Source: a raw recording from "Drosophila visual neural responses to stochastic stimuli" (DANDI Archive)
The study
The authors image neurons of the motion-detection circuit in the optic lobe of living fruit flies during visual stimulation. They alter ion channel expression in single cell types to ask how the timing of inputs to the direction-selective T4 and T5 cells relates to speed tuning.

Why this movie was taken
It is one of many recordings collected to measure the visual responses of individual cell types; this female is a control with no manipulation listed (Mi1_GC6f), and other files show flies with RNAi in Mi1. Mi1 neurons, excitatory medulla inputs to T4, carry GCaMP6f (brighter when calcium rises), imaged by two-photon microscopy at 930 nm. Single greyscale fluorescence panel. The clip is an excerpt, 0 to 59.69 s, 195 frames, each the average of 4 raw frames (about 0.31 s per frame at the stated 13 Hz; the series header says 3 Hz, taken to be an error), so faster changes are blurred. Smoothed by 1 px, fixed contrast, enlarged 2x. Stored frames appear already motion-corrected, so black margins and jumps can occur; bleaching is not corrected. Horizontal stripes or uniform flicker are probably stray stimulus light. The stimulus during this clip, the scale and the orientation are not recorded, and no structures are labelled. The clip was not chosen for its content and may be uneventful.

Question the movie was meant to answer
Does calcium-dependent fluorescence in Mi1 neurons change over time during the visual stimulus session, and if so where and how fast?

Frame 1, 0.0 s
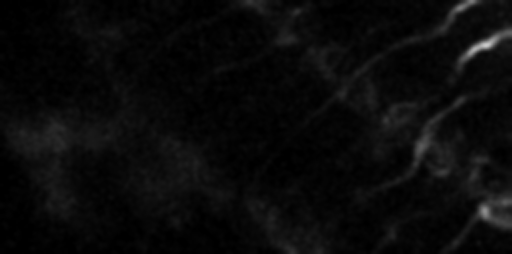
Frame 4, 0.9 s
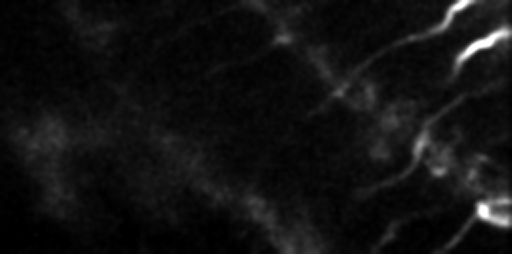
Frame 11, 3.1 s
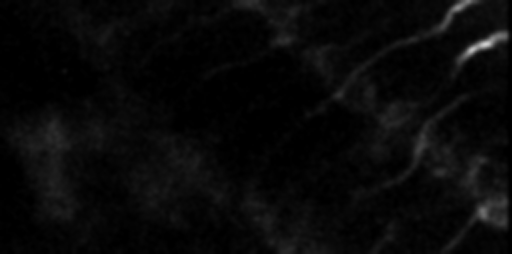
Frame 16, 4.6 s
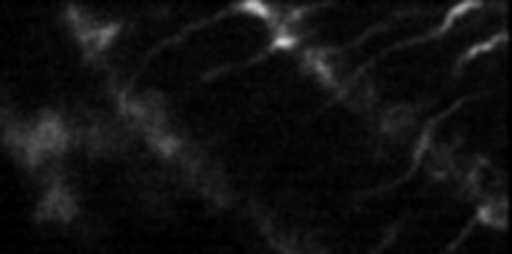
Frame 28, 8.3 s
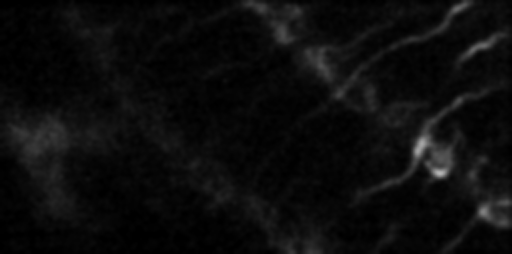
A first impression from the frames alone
A slow plateau signal alternates at about 20 s, half the rate of the Mi1 columns, with fast onset and slow decay. Seen: the haze is present to about 4 s, absent around 8-13 s, present from about 14.5 to 24 s, dim around 29-32 s, back at 33.5 s, present to about 44 s, very dim at 51-53 s, and back by 54.2 s. It comes on within about a second, holds nearly steady while neighbouring Mi1 columns change several-fold, and fades over several seconds. It persists in frames with and without the black margin at the edge, so lateral shift does not explain it. Inference: it reports either processes of another cell type or leaky expression, Mi1 terminals whose visual field has a slower stimulus, or an input that tells alternate 10 s cycles apart. A tonic, poorly modulated signal is unexpected for Mi1. Only about three on-off cycles are visible.

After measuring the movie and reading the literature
One patch beside Mi1 neurons switches slowly
In one of six movies, a single blurred cell-like patch beside the recorded Mi1 neurons switches between a steady bright and a dark calcium state about every 10 seconds; all three switch-ons fall near the start of a stimulus block, but only every other block, and the reason is unknown.

The missing test comes first: no stimulus log or wider session is available here, so why this object alternates is untested. A check on chance also turned against my first draft, which called the switching largely independent of the stimulus.

What is seen is one object in one movie of six. Beyond the deeper Mi1 band lies a dim patch. Mapping every pixel against it gives, in both halves of the movie, the same compact body plus a thin fibre at the bottom edge. Body and fibre rise and fall together (r 0.81; 0.53 for fast changes). It resembles one cell.

Its signal sits at a steady bright level in three cycles (9.3-9.6 units) and near zero between, although a quarter of frames lie between the two because the fall is slow. The rise takes 0.3-0.7 s; the body falls over 4-5 s and the fibre in 2.2 and 0.8 s, with the third fibre fall unmeasurable. The plateau is flatter than nearby Mi1 activity (6-13% against about 33%). Against independence, raw core fluctuations share some fast signal with Mi1 regions (r 0.32-0.41). Movement, focus and stray light do not explain the states.

Faint stripes of stray stimulus light reveal 5 s blocks every 10.0 s. The object switched on within 0.6 s of a block in 3 of 3 cycles, which a free oscillator would do about 0.5-3% of the time (window chosen afterwards). So a link with the stimulus is likely. Yet it skips every second block, although stripe strength and Mi1 activity do not tell the two kinds of block apart. One of three switch-ons came at least a frame before its block; Mi1 regions also did so in 2 of 18 measurements, so this is weak evidence. Fibre switch-offs come about half a second or more before a block, with no visible trigger.

My reading is an off-target cell, probably a neuron. Either the stimulus alternates in a way the stray light hides and the cell prefers one version, which would be ordinary, or the cell itself responds to every second block, which would be unusual. I favour the first slightly. Glia and fly behaviour remain open; a Mi1 cell is unlikely.

None of five other movies shows it, but the same fly's other movie is at a different plane. The source paper could not be read. The nearest paper opened, PMC10522332, shows sustained responses in HS and CH neurons to gratings. What remains new is only the alternation itself, in one cell over three cycles.

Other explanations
1. Block types alternate and the cell prefers one (about 0.45). For: 3 of 3 onsets near alternate blocks. Against: stripe index equal in both types (0.54-0.63); Mi1 mean and SD do not separate them; same-type Mi1 correlations are not clearly higher than different-type ones. Only 5 blocks could be compared and stray light shows little stimulus content.
2. Two-state cell toggled or entrained by identical blocks (about 0.3). For: no visible difference between blocks, flat plateau. Against: switch-offs precede blocks; one switch-on precedes its block.
3. Free-running oscillator or fly behaviour (about 0.2). Against: chance 0.005-0.03. Behaviour not recorded.
On identity: glia about 0.15 (slow fall for; sub-second rise and fibre against); Mi1 terminals or a Mi1 cell out of plane about 0.05 (outside the columnar band, no Mi1-like fluctuation). Fast fluctuations of the raw core do correlate with Mi1 regions: r 0.34, 0.32 band and 0.41 left patch. Within plateaus, band r is -0.01 but left-patch r stays 0.44, and 0.39 after background subtraction, so bleed-through or a shared input is not excluded.
Focus, drift, stray light: under 0.03.
Processing: see tried_and_rejected.

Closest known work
Nearest opened: PMC10522332 (passages). HS and CH lobula plate neurons give sustained calcium responses to long high-contrast gratings; CH signals fall for the null direction; uniform interleaves typically last 5 s. Its imaging (930 nm, 6-13 Hz) resembles this dataset's. Same: sustained calcium in optic-lobe neurons. Left as new: one unidentified object alternating over about 20 s, on in alternate blocks, in a recording meant for Mi1. A direction-preferring cell of the HS or CH kind seeing alternating directions would make it ordinary.
PMC6079023 (passages): Mi1 imaged with 19F01-LexA; nothing on such a cell in the passages read; this dataset's driver is unknown.
PMC9651947 (passages): locomotion gates small-object glomeruli; not this signal.
PMC12672718 (abstract): model of sustained to transient responses. PMC10256145 (abstract): contrast normalisation and dynamics. Neither describes this alternation in its abstract.

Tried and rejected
Drift, focus, margin. Stray light as source. Visible alternation of stripes or Mi1. NMF did not isolate the object (best r 0.5). Regressing out Mi1 and whole-frame signals lowered the correlation with state from 0.84 to 0.62. An exponential fits the fall better than a line (rms 0.33 v 0.70, 0.53 v 0.74; tau 3.0 and 4.6 s).
Processing: averaging 4 raw frames (0.31 s) and 1 px smoothing cannot create a 20 s confined two-state signal, but limit rise times and the size of the one-frame lead. A single optical section leaves identity open. The excerpt (780 of 10,105 raw frames) could have caught a short-lived rhythm; edge cropping cuts off the fibre.
Withdrawn after checking: 'not tied to the stimulus', 'all-or-none', 'activity stops abruptly' and 'decay is mere geometry'. Body and fibre reach 80% of their fall at 3.74 v 1.50 s and 22.82 v 22.52 s, so the order of start is similar only once.

